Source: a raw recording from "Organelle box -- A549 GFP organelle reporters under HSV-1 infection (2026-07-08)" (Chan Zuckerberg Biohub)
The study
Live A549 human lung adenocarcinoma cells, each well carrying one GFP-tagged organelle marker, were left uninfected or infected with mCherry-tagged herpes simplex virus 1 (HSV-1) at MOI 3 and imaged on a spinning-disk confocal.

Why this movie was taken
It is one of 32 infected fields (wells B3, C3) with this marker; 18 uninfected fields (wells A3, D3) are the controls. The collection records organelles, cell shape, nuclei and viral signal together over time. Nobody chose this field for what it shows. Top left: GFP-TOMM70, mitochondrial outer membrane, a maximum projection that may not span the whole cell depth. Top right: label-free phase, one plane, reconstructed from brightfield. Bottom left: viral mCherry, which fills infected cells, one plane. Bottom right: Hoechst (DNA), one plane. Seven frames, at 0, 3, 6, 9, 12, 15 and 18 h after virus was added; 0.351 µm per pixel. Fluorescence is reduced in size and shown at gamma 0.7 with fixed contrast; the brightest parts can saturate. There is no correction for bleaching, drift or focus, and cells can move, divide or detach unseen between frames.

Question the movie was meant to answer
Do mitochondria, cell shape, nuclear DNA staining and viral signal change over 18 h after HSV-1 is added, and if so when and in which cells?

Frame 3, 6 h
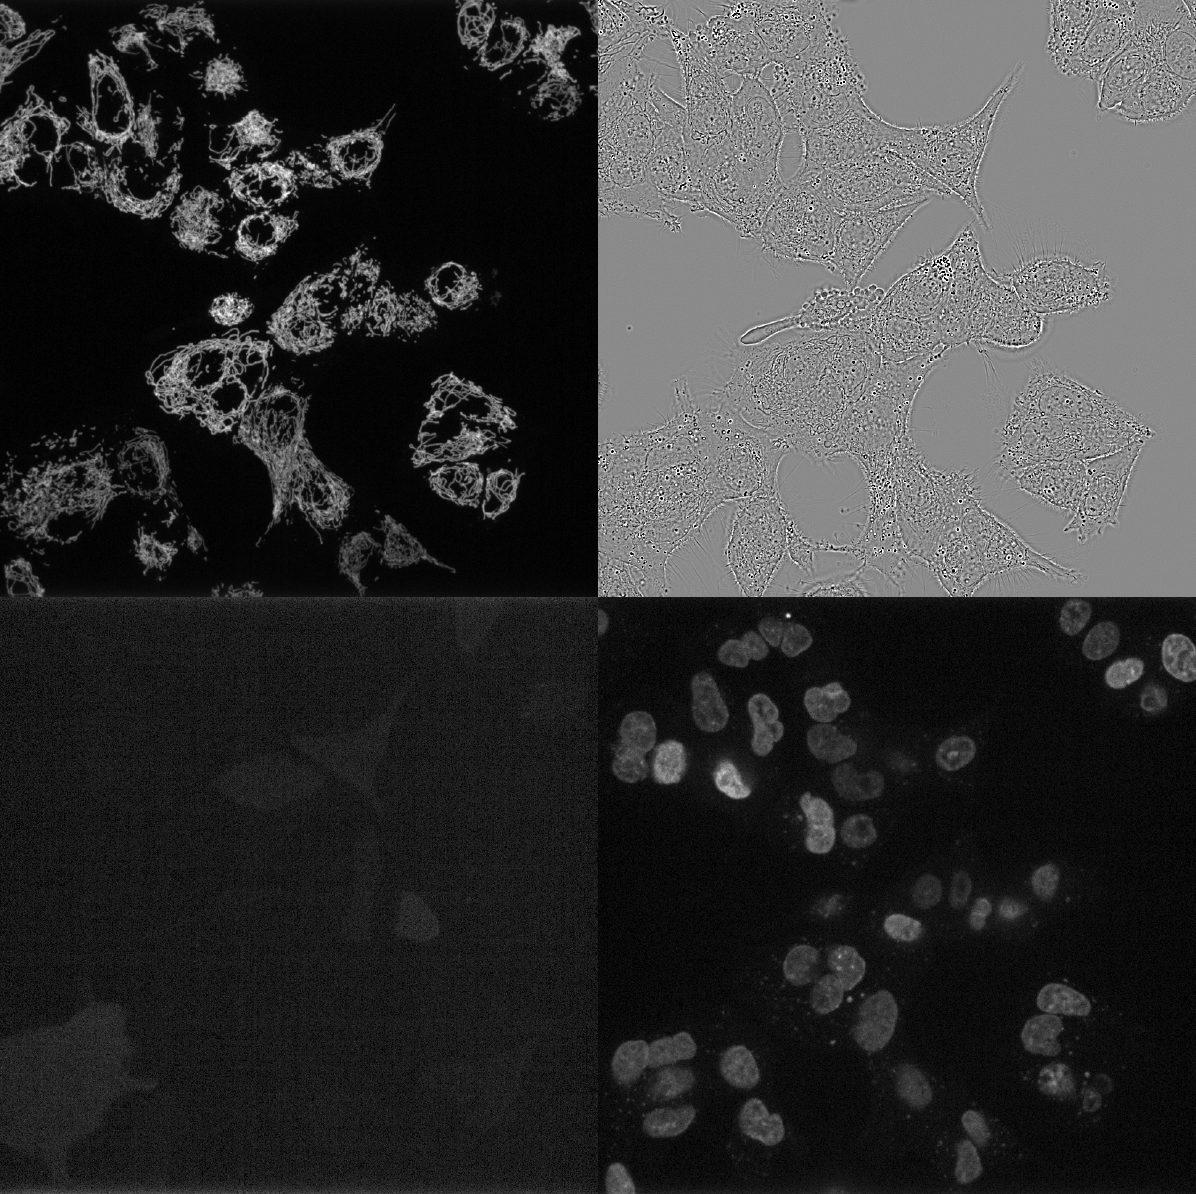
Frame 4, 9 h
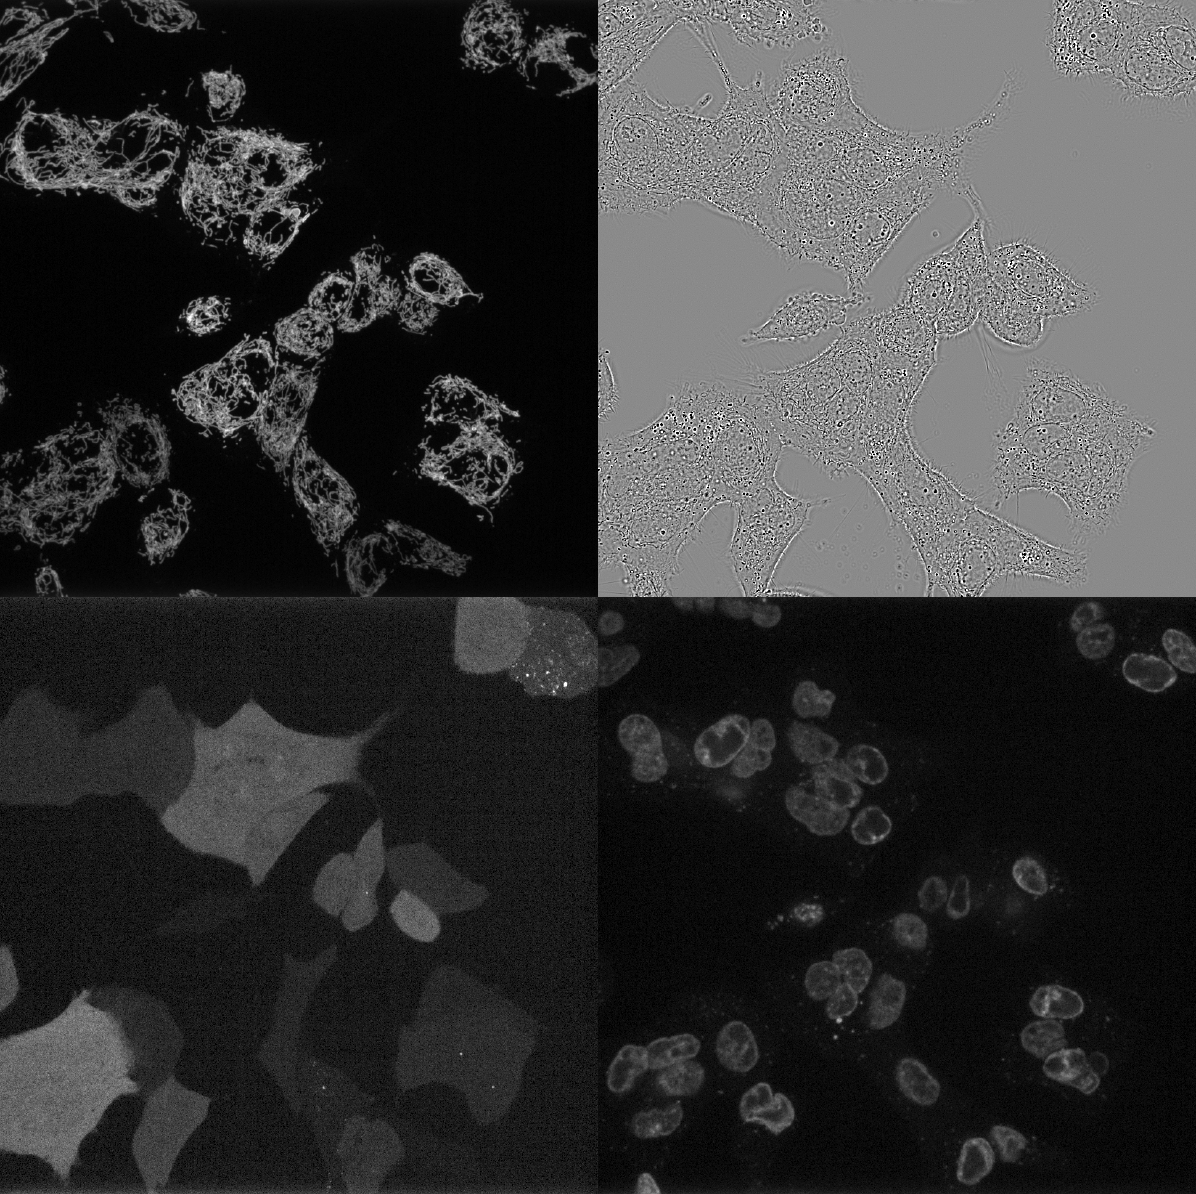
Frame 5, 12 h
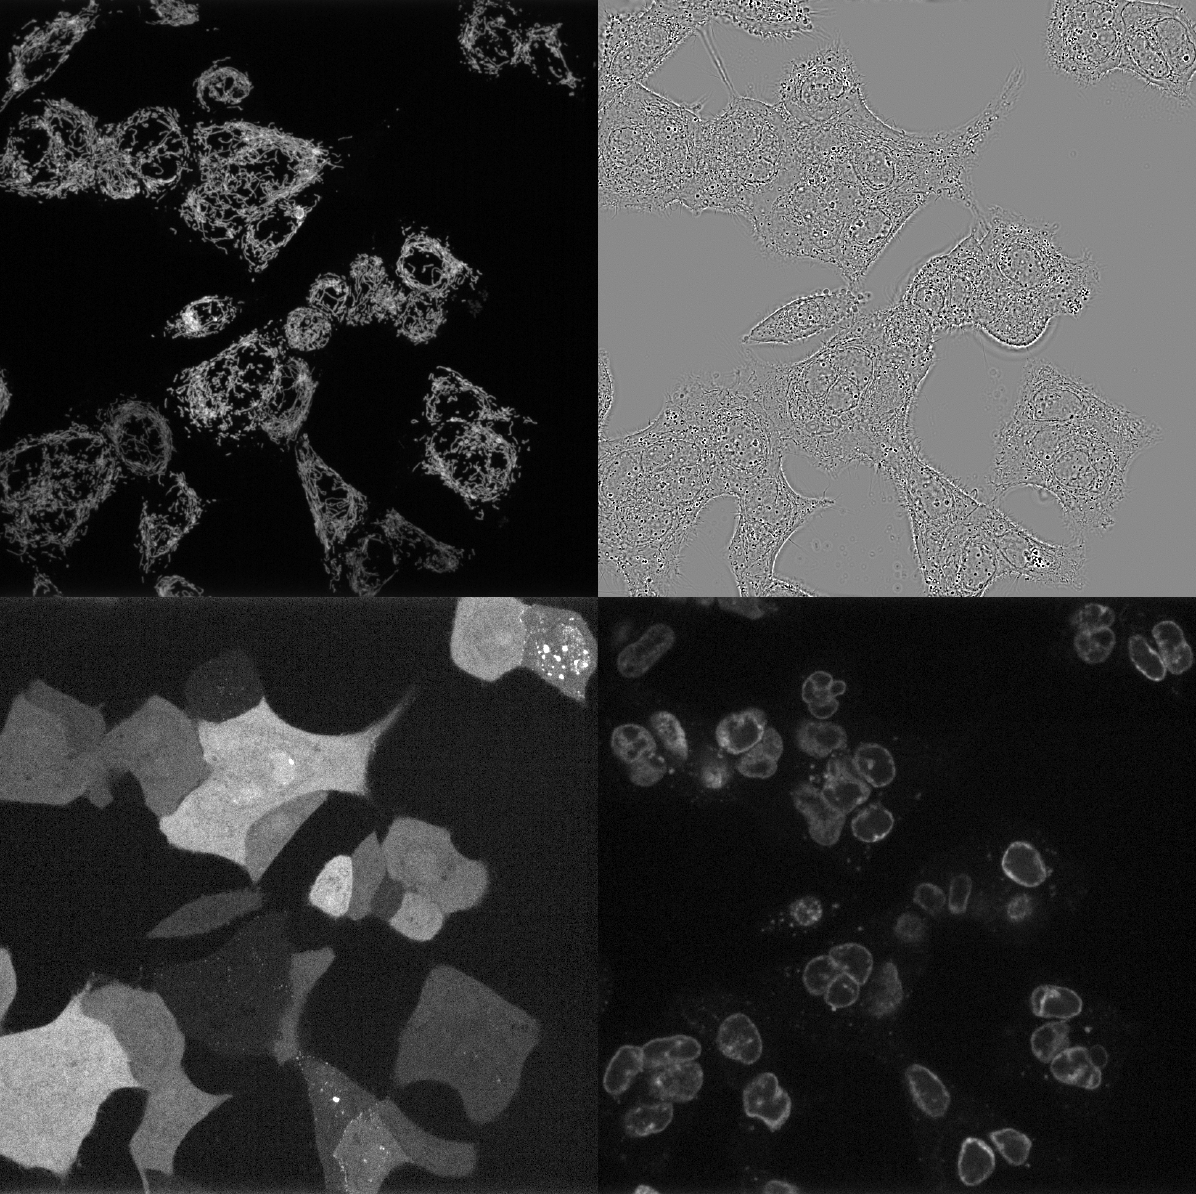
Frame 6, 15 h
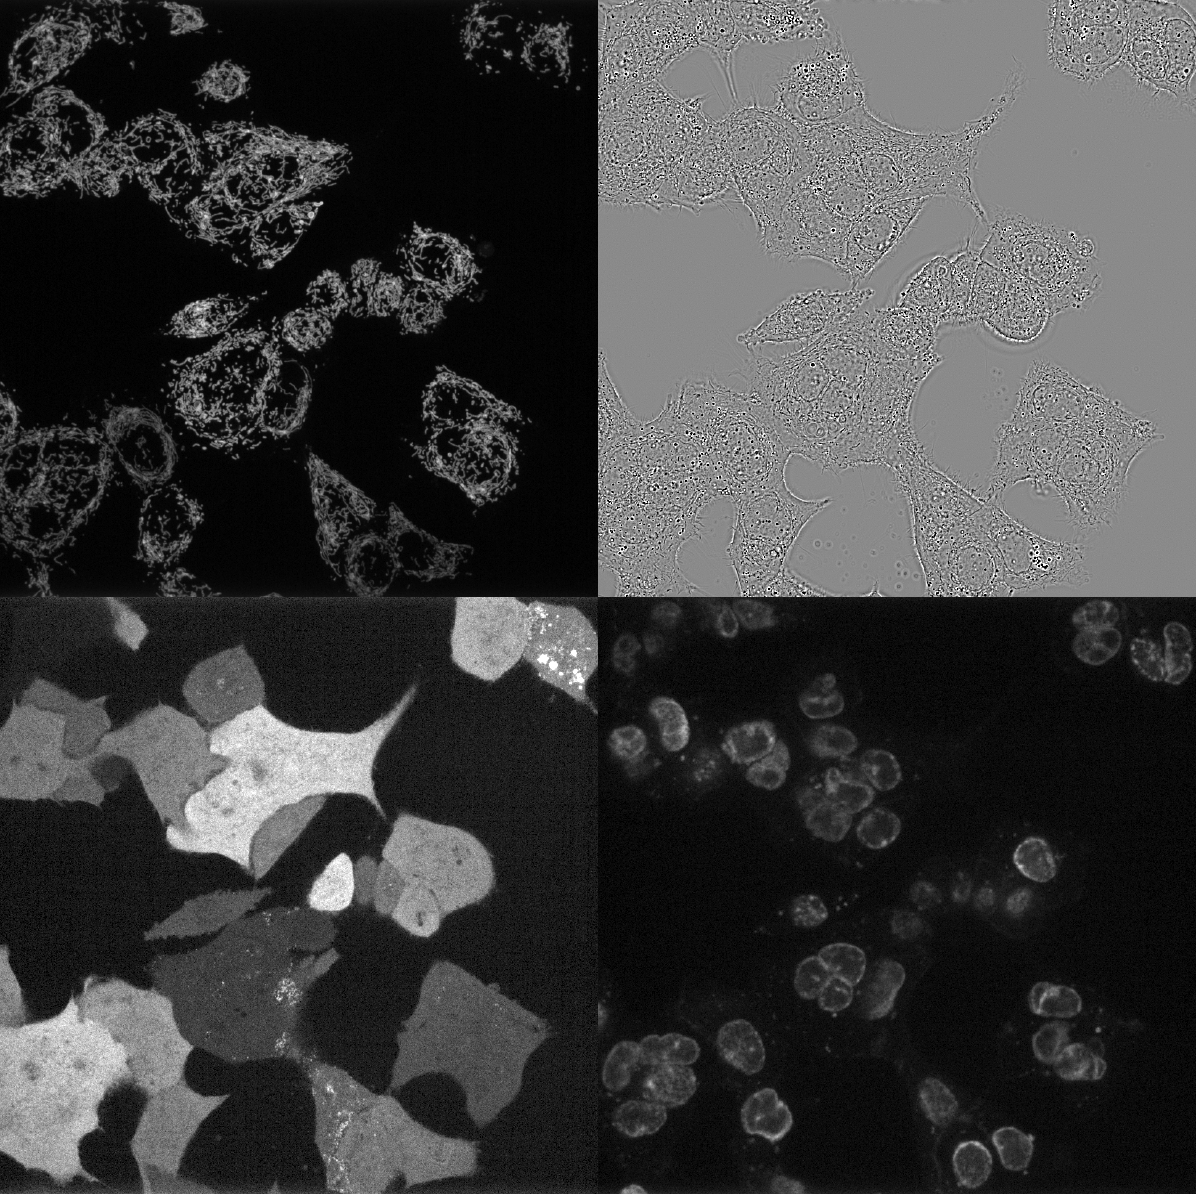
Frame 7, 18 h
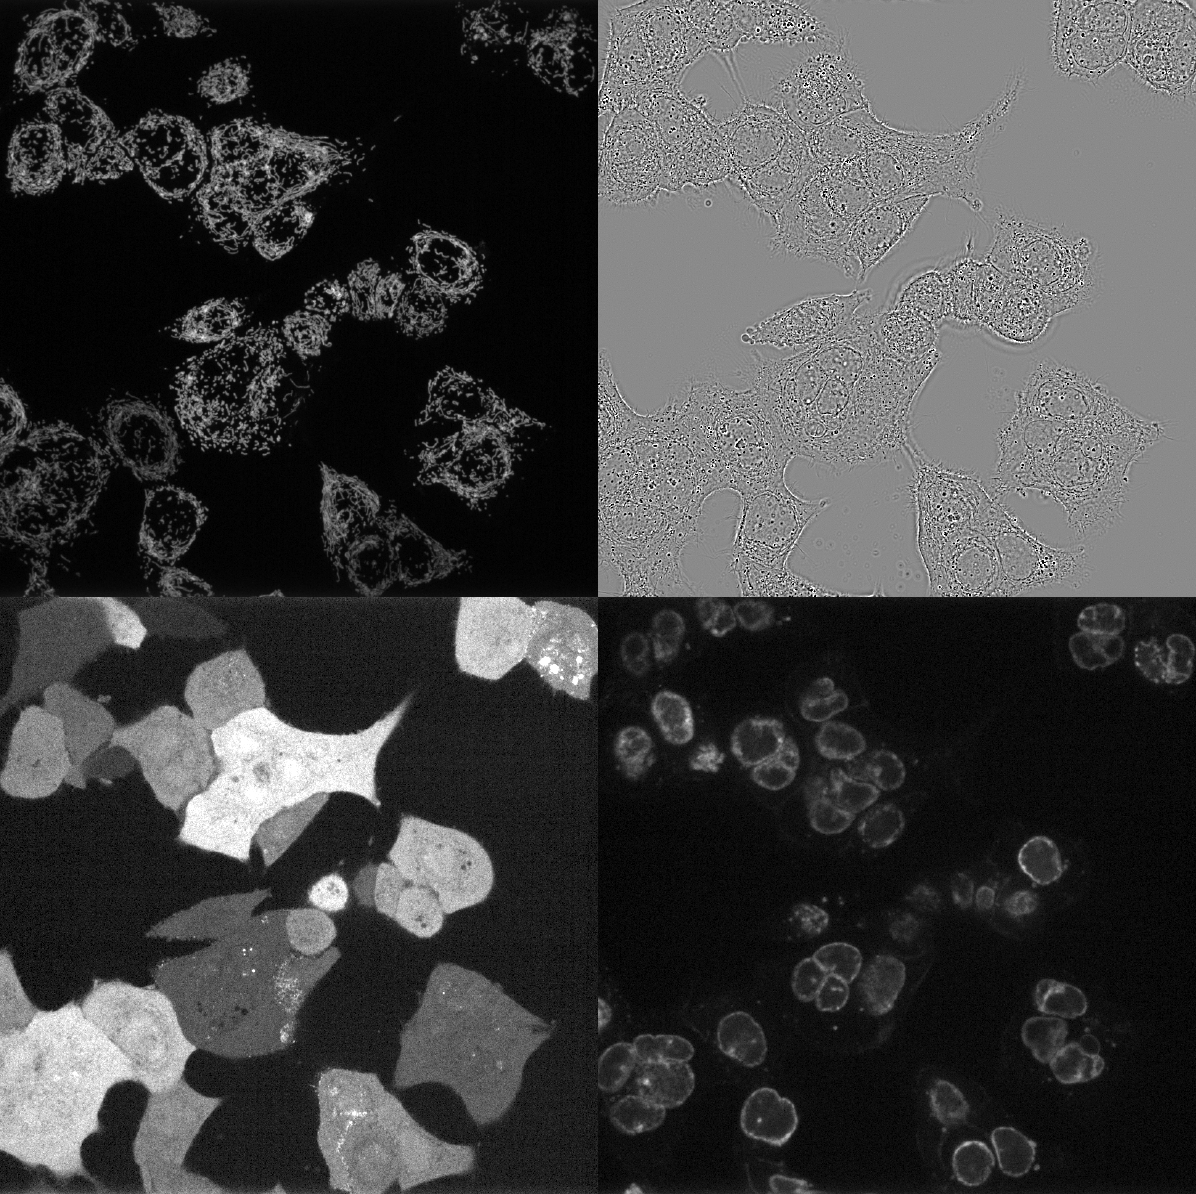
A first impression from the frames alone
Nuclei that seem to share one cytoplasm stay at different stages of infection. Seen: the trinucleate cell is a late, faint mCherry starter at 12 h, yet all three nuclei already have Hoechst rims together. Its neighbour was mCherry-positive by 9 h, and its territory becomes largely continuous with the trinucleate cell at 15 h, but its nucleus lacks a clear rim at 18 h. Known: replication compartments need viral genomes and replication proteins inside that nucleus. Inference: the three original nuclei progress together, probably from a common dose or shared early proteins, whereas a nucleus that joins later does not catch up within 3-6 h. Something local to the nucleus, such as genome entry or genome silencing, would then limit the stage rather than cytoplasmic viral protein. The neighbour may instead overlap without being fused.

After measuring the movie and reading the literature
Unequal infected nuclei, but probably not one cell
In one herpes-infected cell three nuclei hollow out together while the nucleus beside them does not, but viral colour and mitochondria suggest that neighbour was still a separate cell; of two more convincing mergers elsewhere, the added nucleus lagged in one and caught up in the other.

Two tests that the idea needs cannot be run: there is no membrane marker or z-stack to prove fusion, and no stain for viral genomes or replication proteins in each nucleus. The available substitute, the spread of viral mCherry, came out against fusion of the named pair at 15 h.

The nuclear contrast is seen, in one event. By 12 h 3 of 3 nuclei of the trinucleate cell are hollow (index 2.5-3.3; only 3 of 556 uninfected readings exceed 2), although its mCherry has only just appeared. The neighbour was mCherry-positive at 9 h, yet its nucleus reads 1.2-1.4 from 12 to 18 h. Moving the measuring point does not remove the gap. At 9 h there was no gap, and the neighbour nucleus is softer-edged, so a rim outside the single plane remains possible. The rim is an indirect sign of replication compartments.

The shared cytoplasm is the weak part. Two single cells in this field agree end to end within about 15%, but the neighbour's arm is about 1.9 times brighter than the trinucleate body at 15 h and 1.35 times at 18 h. Its mitochondria stay separate at 15 h and largely leave view by 18 h. The likeliest account is two adjacent cells, one being overgrown; overgrowth and damage are inferred. Fusion after 15 h is possible but leaves too little time to test catching up. Cells out of step are ordinary: 40 of 248 mCherry-positive readings are below 1.2, and asynchrony between cells is published.

Two candidate mergers elsewhere split. In field_C_3_4 the newcomer nucleus reads 1.5, 1.2 and 1.2 at 12, 15 and 18 h while two residents read 2.1-2.6; no mCherry step separates them at 12 or 15 h. The margins are narrow in places, and its earlier reading of 1.88 shows the index also follows shape. In field_B_3_8 the newcomer goes from 1.3 to 2.8 and catches up by 15 h. Its five original nuclei were not in step at 9 h (1.2-3.0), so 'original nuclei progress together' is not a rule. Across three further infected fields and this one, nearby nuclei with matching mCherry were no more alike than others (0.53, n = 30, against 0.58, n = 74), a null result.

So the observation is partly right and the inference is not supported by the named pair. The wider idea stands at 1 of 2 candidate mergers, with projection overlap not excluded. Local control by viral genomes is an established theme; what may be new is a lagging nucleus inside a merged HSV-1 cell. Cause and mechanism are untested.

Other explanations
(a) Fusion between 12 and 15 h with a nucleus-limited stage, the reader's idea: about 10%. For: mCherry in the trinucleate cell rises from about 60 to 130 as the border shifts. Against: the 15 h step and separate mitochondria.
(b) Late or partial fusion, 15-18 h: about 15%. For: strip equal to body at 18 h, neighbour mitochondria gone. Against: arm still 1.35x. It would leave at most about 3 h to 'catch up'.
(c) Neighbour's rim missed because the nucleus is tilted or out of plane; can hold with any of the above, about 35%. For: low edge slope at 12-15 h; slope correlates with hollow index (r = 0.65), although a true rim also raises slope. Against: better edge at 18 h, still no rim.
(d) Stage differences are common and need no special cause. For: 40 of 248 mCherry-positive nucleus readings at 12-18 h have an index below 1.2, and mCherry explains little of it (r 0.03-0.20). Nearby pairs with matching mCherry are no more alike than pairs with different mCherry: median |log2 ratio| 0.53 (n = 30) against 0.58 (n = 74), large gaps in 11 of 30 and 31 of 74; 0.57 against 0.61 after requiring sharp edges. Matching mCherry does not prove shared cytoplasm and the readings repeat nuclei over time, so this is a null result, not a disproof of coupling.

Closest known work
Nearest: PMC7948757 (opened in passages): a reporter virus shows HSV-1-infected cells at different stages at the same hour. Same: asynchrony between cells, which covers the named pair. Left as new: only unequal nuclei within one merged cell, seen in 1 of 2 candidate mergers.
PMC6546242 (passages): few genomes start replication per cell, and replication compartments within a cell differ. Same: genome-local control. Differs: no multinucleate cells in the passages read.
PMC9431706 (passages): reactivation decided genome by genome; about 2.0 genomes initiate expression per cell in lytic infection. Differs in system.
PMC5962101 (passages): cell fusion is rare in HSV-1 infection; syncytial mutants or salubrinal cause it, and nuclei in syncytia are counted. Differs: stage of each nucleus not in the passages read.
PMC6832731 (passages): replication compartments enlarge as Hoechst-stained host chromatin moves to the nuclear edge. Same: meaning of the rim. Differs: no comparison of nuclei in one cell in the passages read.
No paper found on nuclei of one fused HSV-1 cell at different stages; only open titles and abstracts were searched.

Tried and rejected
Tests the claim needs: (i) proof of fusion (membrane marker or z-stack): cannot be run; the mCherry-step substitute came out against fusion at 15 h. (ii) Rim not missed by focus: cannot be run with one Hoechst plane; edge slope leaves it open. (iii) Viral genome or ICP8 per nucleus: cannot be run. (iv) Repeat in other fields: run, 1 of 2. (v) Do nuclei with matching mCherry agree in stage more than others: run, null.
Measurements against my own readings: the joined nucleus in field_C_3_4 read 1.88 before merging and while mCherry-negative, then 1.5, 1.2, 1.2, so the index also responds to shape and normal chromatin (5 of 30 mCherry-negative nuclei in infected fields exceed 1.5 at 9 h, 0 of 30 exceed 2). Its jitter range at 12 h (1.38-1.53) overlaps one resident (1.24-2.90), and at 18 h is only just separate (1.11-1.28 against 1.29-2.52). In field_B_3_8 one original nucleus stayed at 1.3-1.4 to 18 h, possibly from focus; one edge point at 12 h read 374 against 492. Two field_C_3_4 sample points (200 at 15 h, 287 at 18 h) fell on another overlapping cell.
Discarded: automatic segmentation, which merged the trio; mCherry boxes on granules; two control points on background.
Processing: the GFP maximum projection can stack two overlapping cells and so mimic mixed mitochondria, in the candidate mergers too, and may miss mitochondria leaving its depth (the 18 h loss). The single Hoechst plane can hide a rim. Gamma was undone; no time averaging was used; 3 h gaps hide the merging itself.

